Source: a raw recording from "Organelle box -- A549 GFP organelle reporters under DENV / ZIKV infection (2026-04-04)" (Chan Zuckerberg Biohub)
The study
Live A549 human lung adenocarcinoma cells, each well carrying one GFP-tagged organelle marker, were imaged in 3D every 6 h on a spinning-disk confocal under three conditions: uninfected, dengue-infected or Zika-infected. For this marker there is one well per condition, and fields of one well may overlap and are not independent replicates.

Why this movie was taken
It is one of 8 dengue fields (well A2) with this marker, part of a systematic collection and not chosen for what it shows. Left panel: GFP-tagged LAMP1, a lysosome marker, as a maximum projection that may not span the cells' whole depth; gamma 0.7, fixed contrast, brightest parts can saturate. Right panel: label-free phase of the same field, one plane, reconstructed from brightfield. 0.352 µm per pixel. Five frames, at 0, 6, 12, 18 and 24 h after the first; filming began a few hours after virus was added, exact delay and dose not given. No channel reports which cells are infected. Cells can move, divide or detach unseen between frames. No correction for bleaching, drift or focus was added.

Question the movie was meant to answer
Do the amount, brightness and distribution of the LAMP1 signal, and the cells' shape and number, change over 24 h in a dengue-exposed well, and does any change differ from the uninfected and Zika wells?

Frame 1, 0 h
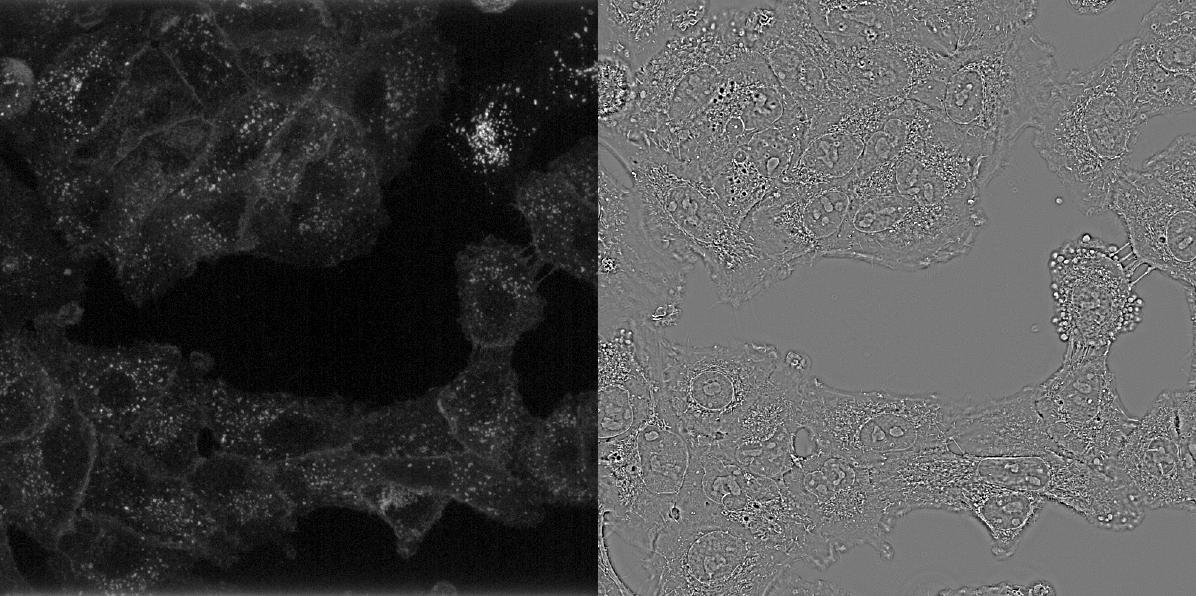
These A549 cells are lung epithelial-like cancer cells whose lysosomes are reported by GFP-tagged LAMP1, a heavily glycosylated protein of the lysosomal membrane. New LAMP1 leaves the ER through the Golgi and reaches late endosomes and lysosomes directly or by way of the plasma membrane (PMC13193097), so some also marks the cell surface. Lysosomes digest endocytic and autophagic cargo. In other work, dengue enters by endocytosis, fuses in acidified endosomes, replicates on remodelled ER and alters autophagy, so the experiment asks whether the lysosomal system changes as infection proceeds.

A few hours after exposure, most cells look healthy: they are spread in cohesive sheets around open gaps, with intact nuclei and clear nucleoli. Their lysosomes are small, separate puncta scattered through the cytoplasm or gathered beside the nucleus, and fainter LAMP1 outlines cell borders. Marker levels already differ: one cell near the upper gap carries a dense, very bright cluster with little surface signal, another bright cell is partly in view beside it, and a small wedge-shaped cell holds a compact juxtanuclear pool, possibly Golgi plus clustered lysosomes. One narrow, blebbing cell hangs on to its neighbours by thin strands; it may be stressed, dying or respreading after division. Rounded cells already sit at the upper and left margins, with LAMP1 over their whole surface, and a spread cell at upper left is packed with dense granules, perhaps lipid droplets. None of this identifies infected cells, so this frame serves as the baseline.

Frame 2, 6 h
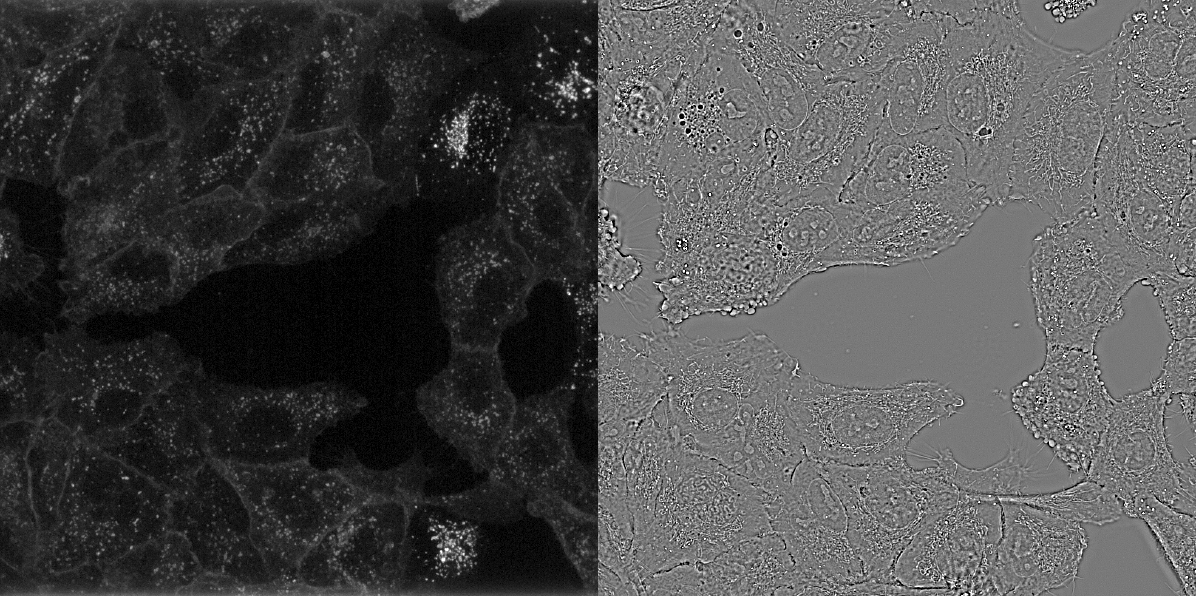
Over these six hours the A549 cells mainly rearrange their contacts and edges, with no field-wide shift in LAMP1. The narrow, blebbing cell has respread: its blebs are mostly gone, and a continuous LAMP1-marked border has replaced the thin strands to its upper neighbour. That argues against it having been dying. The cell below now has a beaded free edge, so blebbing here seems transient, probably accompanying local contraction or respreading.

Elsewhere, the upper sheet has met the cells across the upper gap, while the lower sheet has parted, leaving a tapered cell end and a thin lamella. At the opposite margin a cell has pulled back, trailing retraction fibres that mark former adhesions.

Lysosomes remain discrete puncta, often juxtanuclear. New very bright, clustered cells appear at the lower and lateral margins, lacking obvious surface LAMP1 like the earlier bright cell. They probably migrated in, though increased signal in a resident cell is possible. Neither change is specific to dengue.

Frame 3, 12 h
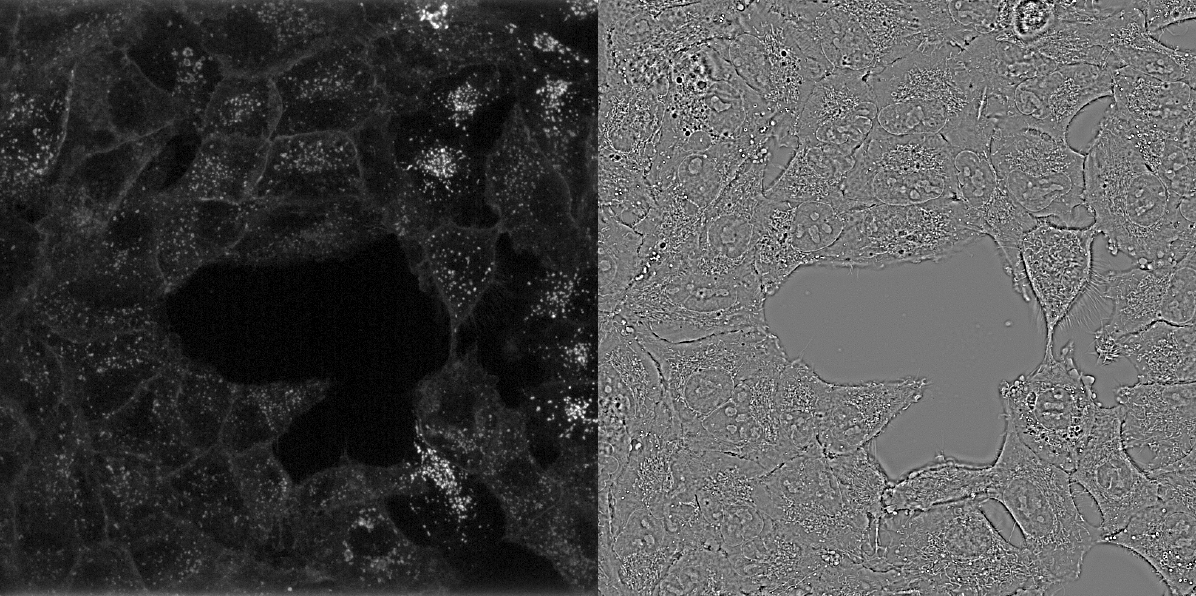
The A549 sheets are closing the open space by crowding and spreading. Upper and lower cells now meet along one side, so the long gap has become a smaller, enclosed hole.

Division probably contributes. Where the upper LAMP1-bright cell spread around one large nucleus, two compact clusters now lie beside separate nuclei, and their combined signal is about that of the single cluster six hours ago. That is what sharing one lysosome pool between daughters would give, and the neighbouring bright cell is still accounted for, although mitosis was unseen and an arrival is not excluded.

Closure involves local pulling too. The two cells that shared a broad border beside the gap are now joined by a thin strand; the upper one is wedge-shaped, with retraction fibres along its far side, as if under tension between remaining adhesions. The lower one has lost most of its beaded edge, which supports transient blebbing.

The strongly LAMP1-bright cell near the lower margin has probably extended about 25 µm to the gap, its lysosomes drawn from a compact cluster into a streak along its long axis, presumably on microtubules. More bright cells occupy the lateral margin. One dim upper cell carries LAMP1 rings up to 2–3 µm across around dense bodies, probably enlarged lysosomes or related storage organelles. Most other cells keep dim, discrete puncta; a dengue effect is not established.

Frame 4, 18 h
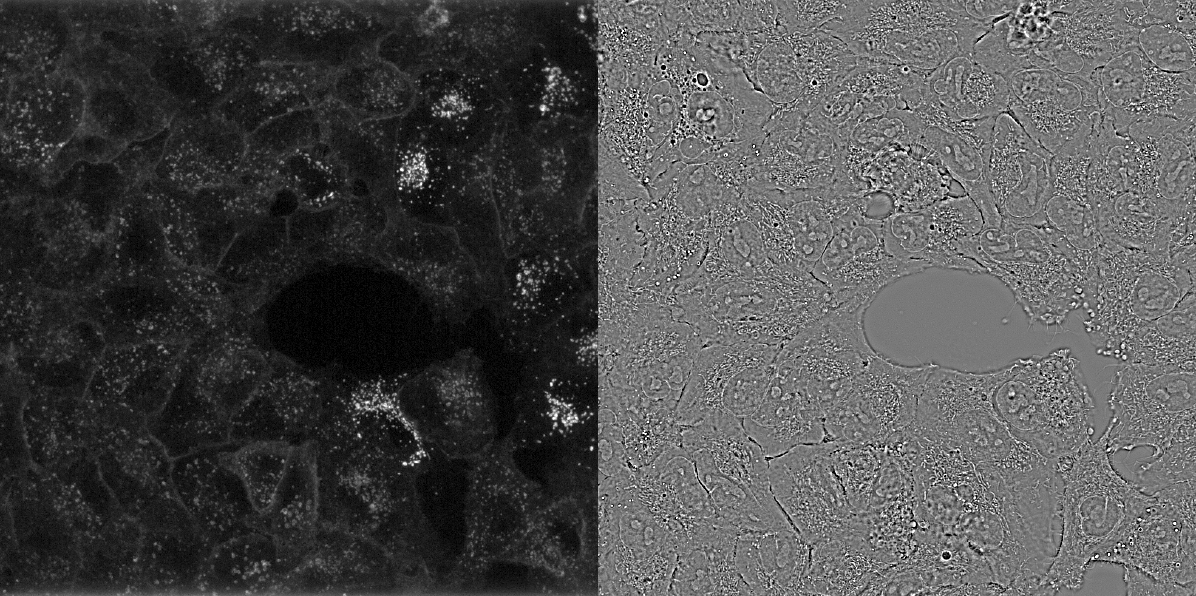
The A549 sheet keeps closing its central hole, which shrinks from about 4,100 to 1,700 µm². The cells at the end of the hole away from the strand have advanced about 35 µm, and the lower cells have filled the notch below it, so several margins contribute. The remaining margin is smooth and oval, consistent with cells spreading under shared edge tension; in other epithelia concave edges close by such purse-string movement and convex ones by crawling (PMC12527913), but actin is not labelled here. The strand beside the hole is gone, so the hole now opens into a side channel. Blebs line the free edges on both sides, which fits blebbing that recurs when contacts are lost.

The LAMP1-bright cell has probably moved to the front, its lysosome pool shifting a further 24 µm or so. Its lysosomes curve round the gap-facing side of its nucleus and trail along one flank, perhaps positioned by a reoriented microtubule array. Behind their trailing end lies a thin, LAMP1-poor lamella, probably the rear of this same cell. The two upper bright clusters persist, one more compact.

At the upper margin, a rounded cell has become a heap of bubble-like fragments, probably dying; rounded cells have occupied that margin since the first frame. A few other cells look coarse or vacuolated, notably one above the hole, from stress, crowding, rounding or overlap. Dim, discrete lysosomes still predominate elsewhere, and these sporadic changes cannot be assigned to dengue.

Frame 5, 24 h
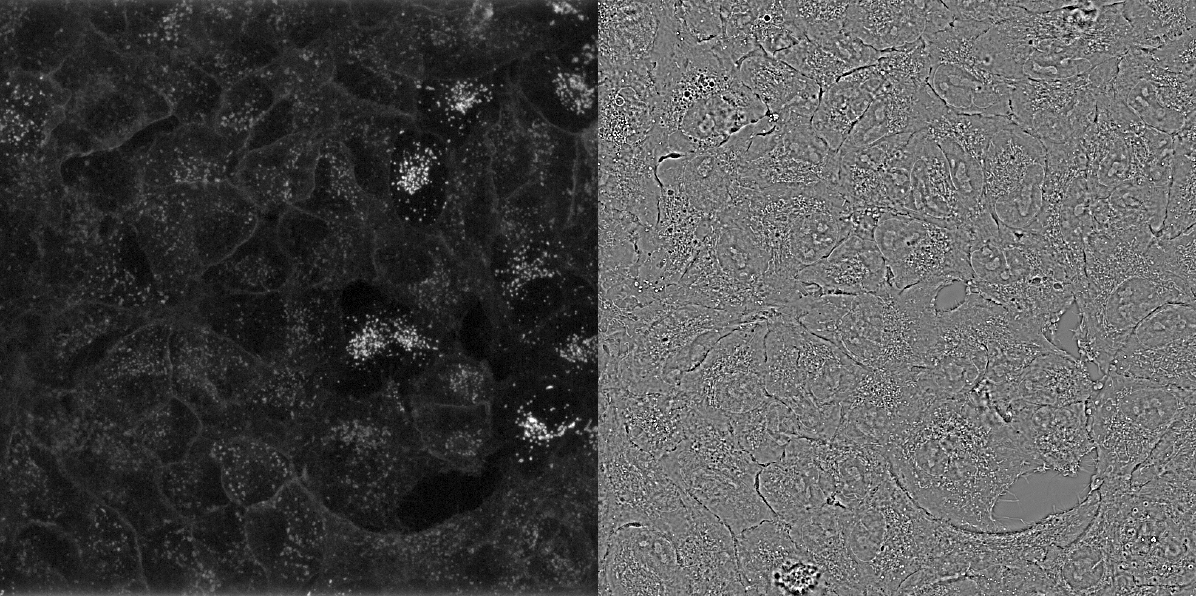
The A549 sheet has nearly finished closing its central hole, leaving two small remnants. The LAMP1-bright cell now lies within the former opening, its lysosome pool another 29 µm or so further on, supporting its advance at the front. Its lysosomes have left the curved streak for two broad, adjoining clusters. A short boundary seen in phase runs between them, which favours division, but the daughters' outlines are unclear and repositioning around one nucleus remains possible.

Just below, the dim cell beside the old gap probably divided: it had one nucleus and one lysosome cluster, and two clusters now flank a new LAMP1-marked border, although mitosis was unseen. Proliferation may therefore help fill the sheet. Closure is not one-way, however: a new gap has opened where the thin, lysosome-poor lamella lay, with fine retraction fibres and a smooth, arced margin suggesting tension. The bright cell's rear probably let go there as its body moved forward, so the advance that filled one hole may have opened another.

The coarse patch above the old hole has given way to smooth, spread cells, so that change was reversible or was an overlap. The granule-packed cell at upper left keeps its granules, with coarse material still overlying its nucleus. A bubbling heap at the lower margin is probably another dying cell. Most cells still keep dim, discrete lysosomes, so this field shows no uniform LAMP1 response over 24 h; attributing anything to dengue needs the uninfected and Zika wells.

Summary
A549 cells use lysosomes to digest endocytic and autophagic cargo, while GFP-LAMP1 marks these organelles and, more faintly, the cell surface. At 0 h, most cells held dim, scattered or juxtanuclear lysosomes in cohesive sheets around a wide gap. By 6 h, a blebbing cell had respread and joined its neighbour, while part of the lower sheet had parted. By 12 h, advancing cells had enclosed the gap; by 18 h it had shrunk from about 4,100 to 1,700 µm² with a smooth, oval margin, probably under shared tension. By 24 h only small remnants stayed open, although a new gap had appeared below.

A LAMP1-bright cell first seen at the lower margin probably moved to the front at 4–5 µm/h, its lysosomes passing from cluster (6 h) to streak (12 h), nuclear-side curve (18 h) and two broad clusters (24 h). The new gap opened where its rear lamella had probably been. Spreading and migration drove closure, probably helped by divisions of an upper bright cell (6–12 h) and a dim cell beside the gap (18–24 h). Sporadic cells became coarse, some only briefly, or fragmented.

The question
The movie answers this partly. From 0 to 24 h, most cells kept dim, discrete lysosomes. Outside the bright cells, LAMP1 puncta per cell-covered area stayed level (about 4.9 to 5.2 per 1,000 pixels). Total LAMP1 signal rose about a third, mostly because open space fell from about 23% to under 1% of the field. Bright clusters roughly doubled or more between 0 and 12 h and persisted to 24 h; arrival and at least one probable division explain part of this. Cell number probably rose but was not counted, cells became more crowded, and apparent deaths (18 and 24 h) were few.

Closure is not dengue-specific: two uninfected fields filled in similarly. There, puncta per covered area fell by about two thirds, from a lower start (2.4 and 3.1), whereas two Zika fields held level or rose slightly. Another field of the dengue well fell by about a third, so fields of one well disagree. LAMP1-bright clusters also occur in the Zika fields but are rare or absent in these two uninfected ones. With one well per condition, differences already present at 0 h, and infected cells unmarked, clonal makeup, density or focus could explain this; no dengue effect is established.

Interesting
1. LAMP1-bright cells combine intense lysosomal clusters with little visible surface LAMP1, whereas dim cells show outlined borders. This contrast recurs in every frame and in Zika-exposed cells, so I am fairly confident of it. The upper bright cell kept its total signal when one cluster became two, as expected if the trait is inherited. It could reflect a distinct expression clone, different LAMP1 sorting or autofluorescent granules. Imaging untagged cells, staining surface and total LAMP1, and tracking lineages would separate these.

2. Free edges bleb transiently where contacts are sparse or lost (0, 6 and 18 h), and the sheet reopens below at 24 h, behind the advancing bright cell, while closing above. Contractile tension may cause both; confidence is moderate. Blebbing also occurs in uninfected cells. Minute-scale imaging of actin and myosin with blebbistatin would test this.

3. Dense bodies differ in their LAMP1 coats. One upper cell at 12 h has LAMP1 rings up to 2–3 µm across around dense bodies, as swollen lysosomes or lamellar bodies, the lysosome-related surfactant stores of alveolar type II cells (PMC8750383), might show. The upper-left cell is packed with granules from 0 h onward without matching bright rings, so these may be lipid droplets; the coarse material over its nucleus at 18 and 24 h may be a rounded cell or remnant lying on top. Confidence is moderate for the rings and low for identities. Lipid, dextran and surfactant-protein labels, plus viral antigen staining, would identify them and test any link to infection.

